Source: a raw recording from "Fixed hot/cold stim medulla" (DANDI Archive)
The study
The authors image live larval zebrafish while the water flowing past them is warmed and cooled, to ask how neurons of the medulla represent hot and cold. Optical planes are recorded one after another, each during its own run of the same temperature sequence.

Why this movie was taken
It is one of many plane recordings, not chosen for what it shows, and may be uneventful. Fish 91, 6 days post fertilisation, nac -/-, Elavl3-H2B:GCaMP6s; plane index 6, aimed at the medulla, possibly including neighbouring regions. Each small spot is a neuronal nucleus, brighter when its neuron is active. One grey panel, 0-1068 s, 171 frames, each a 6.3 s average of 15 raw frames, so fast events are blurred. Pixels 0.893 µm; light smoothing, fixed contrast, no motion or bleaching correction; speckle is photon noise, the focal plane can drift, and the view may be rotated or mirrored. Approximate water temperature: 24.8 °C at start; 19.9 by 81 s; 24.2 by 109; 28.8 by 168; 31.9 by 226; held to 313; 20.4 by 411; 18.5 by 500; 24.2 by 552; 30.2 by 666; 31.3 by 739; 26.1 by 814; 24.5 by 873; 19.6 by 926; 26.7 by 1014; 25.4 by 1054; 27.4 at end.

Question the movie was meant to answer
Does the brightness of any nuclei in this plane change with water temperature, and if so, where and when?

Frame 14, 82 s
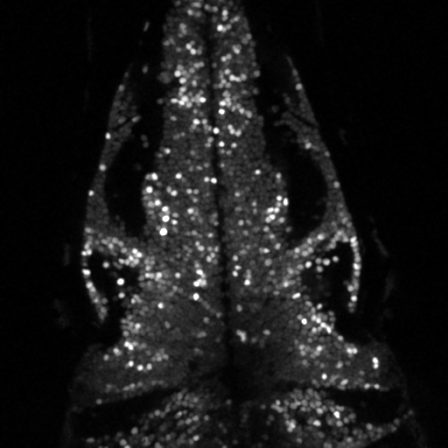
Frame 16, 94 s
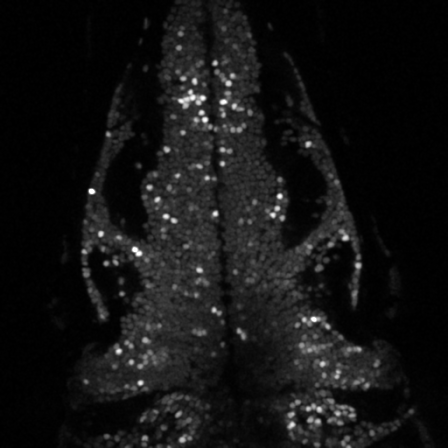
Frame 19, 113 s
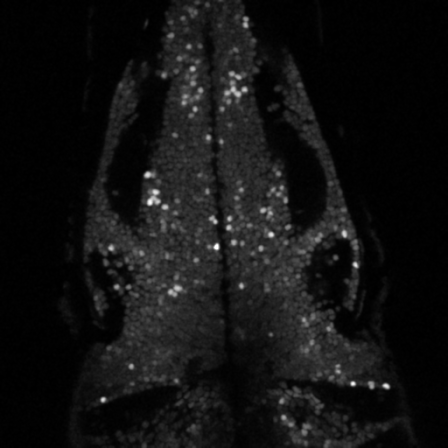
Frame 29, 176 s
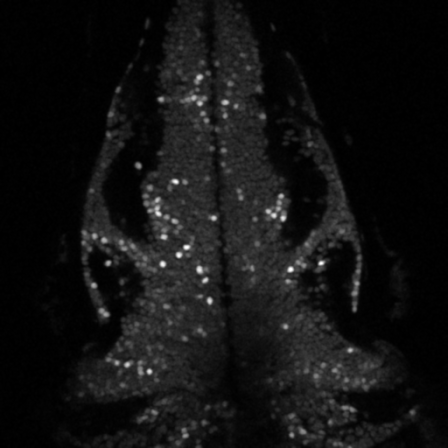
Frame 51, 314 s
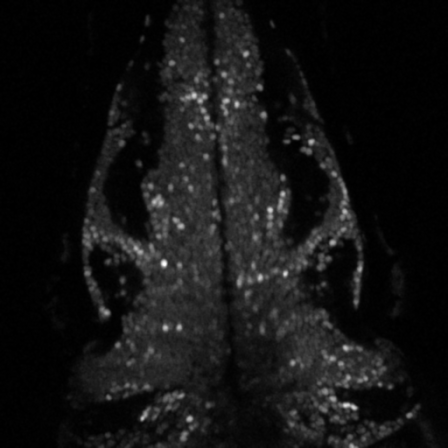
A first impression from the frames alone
Caudal-end neurons fire as a group only at the cold minima, starting about when mid-hindbrain recruitment peaks. Seen: dozens of caudal-end nuclei are lit at 82 s, 452-515 s, 942 s and 974-986 s. They are largely quiet at 69, 396-427 and 911-936 s, although cold recruitment elsewhere is already strong. My earlier notes record a pause at 955-967 s in constant cold and silence once the water passes about 21 °C. Each onset falls near the end of fast cooling, when mid-hindbrain activity has peaked or begun to adapt. The delay after reaching about 20 °C differs between episodes, and is longest in the third. A fixed temperature threshold does not explain the variable delay or the pause. Inference: a handoff, release from inhibition, slow integration of cold, or cold-enabled intermittent motor output. Hindbrain neurons near the spinal cord include premotor cells (established), but no motor record exists here.

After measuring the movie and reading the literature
Brain-cord border neurons fire late during cold
In one young zebrafish, about half of the nerve cells examined where the brain meets the spinal cord brightened strongly and nearly together late in two long cold spells, in three of three suitable image planes, though many were also weakly active at other times and the cause is untested.

The cause is untested: there is no tail, nerve or muscle record, no long hold near 19-20 °C and no manipulation. All strong cases come from one fish of two.

What is seen is narrower than the first report. Where the hindbrain narrows into the spinal cord, about half of the sampled nuclei (19 of 39 in this plane, 20 of 46 and 13 of 29 in two neighbours) brighten most strongly late in the two long cold spells. In this movie they switch on within one 6.3 s frame at 75, 440 and 943 s, with 68-84% of the 19 stepping, and the unselected regional mean steps at the same frames. The cells were chosen on the second spell, so the fair tests are the others: the third spell in 3 of 3 planes, the brief first dip in 1 of 3.

Refocusing is not the cause at 440 and 943 s: low-activity tissue elsewhere hardly changes and the resting nuclei are visible just before. The 75 s event is less clean, because the plane moved and 65% of mid-hindbrain cold cells jumped too. The equivalent control for plane 10 was not obtained, and slow drift makes late amplitudes uncertain.

Several measurements go against a cold-only or handoff reading. The same sets are weakly active at 24.8 °C at the start, most in plane 10; plane 8 shows activity at 26-30 °C; and planes 8 and 10 fire partly at 911-917 s, during cooling. Plane 8's third onset builds over about 20 s. The selected mid-hindbrain cells fade as the caudal group rises, but they were chosen for early activity; among 134 unselected mid-hindbrain nuclei the active fraction is flat from 409 to 490 s. The variable delay depends on the threshold: from 21 °C it is 0, 31 and 31 s.

I favour intermittent motor-related output made more likely by prolonged cold (about 60%). Intermittency, pauses in steady cold and smaller events in mild water fit it. The nearest opened paper shows caudal medullary V2a neurons active in forward swimming (PMC10545542), without a temperature series. What remains new is only the timing relative to long cold. A time-in-cold or handoff circuit is less likely (about 20%); drift, a fixed threshold and a direct thermal effect less still.

Averaging 15 frames could merge bouts into sustained light and limits simultaneity to 6.3 s, but would not create the delay. Fish 88 shows only one brief medulla-wide event, at 955 s. No paper on this dataset was found among openly licensed texts. The decisive test is long cold holds with motor-nerve recording and a focus-tracked volume.

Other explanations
1) Time-in-cold integration, or handoff/release from mid-hindbrain cold cells (about 20%). For: in selected mid cells the median falls from 2.9 to 0.9 (402-502 s) while caudal rises from 0.2 to about 3; in the third episode, not used for selection, z8 and z10 mid cells peak at 930 s, before the late caudal onset. Against: the fraction of unselected mid nuclei does not fall by 490 s; z6 onsets fall before, after and at the mid peak; z8 and z10 fire partly at 911-917 s while mid cells are still rising. The caudal pause overlaps a gradual mid decline (2.6 to 1.35), so it does not decide.
2) Fixed temperature threshold (about 5%). Onsets at 20.4, 19.8 and 19.3 °C in z6; z8 and z10 do not recruit in the first dip to 19.6-19.9 °C. A threshold near 21 °C plus a constant 31 s would fit the two later z6 onsets, but not the first, the pause or the earlier partial events.
3) Focus or thermal drift (about 10%). Real between temperatures; no step at 440 or 943 s in z6, a small dip at 453 s in z8, not checked in this way in z10. A check's caudal depth score does jump at onsets, but it uses pixels whose activity changes.
4) Direct cold effect on indicator or tissue (about 5%). Against: patchy, delayed, and pauses in constant cold.

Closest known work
Nearest: PMC10545542 (opened at search terms). Medial V2a reticulospinal neurons of the caudal medulla are active during forward locomotion and encode bout duration and frequency. Same: caudal medullary group activity. Differs: electrically evoked or spontaneous swimming, experiments at 20 °C, no temperature series, identified cells. Left as new: only the timing relative to long cold, in one fish with unidentified cells.
PMC12151342 (opening and keyword passages): cites mixed thermosensory-motor neurons in larval zebrafish; 25-28 °C behaviour, nothing found on medulla or deep cold.
PMC8996001 (passages): gradual cooling with an 11 °C target gives a calcium surge in pretectum and hindbrain; far colder, not a caudal group at 19-20 °C.
PMC6134141 (passages): hindbrain activity during optomotor swimming, struggles excluded, no temperature.
PMC7618495 (keyword search): modular reticulospinal commands; no passage matched cold, temperature, struggle or caudal hindbrain.

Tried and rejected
- Focus change as the cause of onset: rejected for 440 and 943 s in z6, not for 75 s, weaker for z8, not available for z10.
- Whole-image displacement or blur at z6 onsets: 0.14-0.32 px, ordinary; sharpness ratio 0.91 at 75 s, 0.98 and 1.03 later.
- Cell-selection bias: the unselected box mean steps at the same z6 frames, but episode 2 remains circular for the selected sets, and the mid-hindbrain decline is not seen in the unselected fraction.
- Cold exclusivity: rejected. Most apparent activity at 113-140 and 540-640 s is at another depth and was not used.
- Raw-data handling: 15-frame averaging limits 'together' to within 6.3 s and can turn repeated bouts into sustained light, but would not create a delayed onset. Light smoothing, fixed contrast and saturation (about 0.2% of pixels) affect amplitude, not timing. A single drifting plane can change which cells are seen. My registration was rigid.
- Generalising to fish 88: no sustained equivalent.
- One script failed on a typing error.

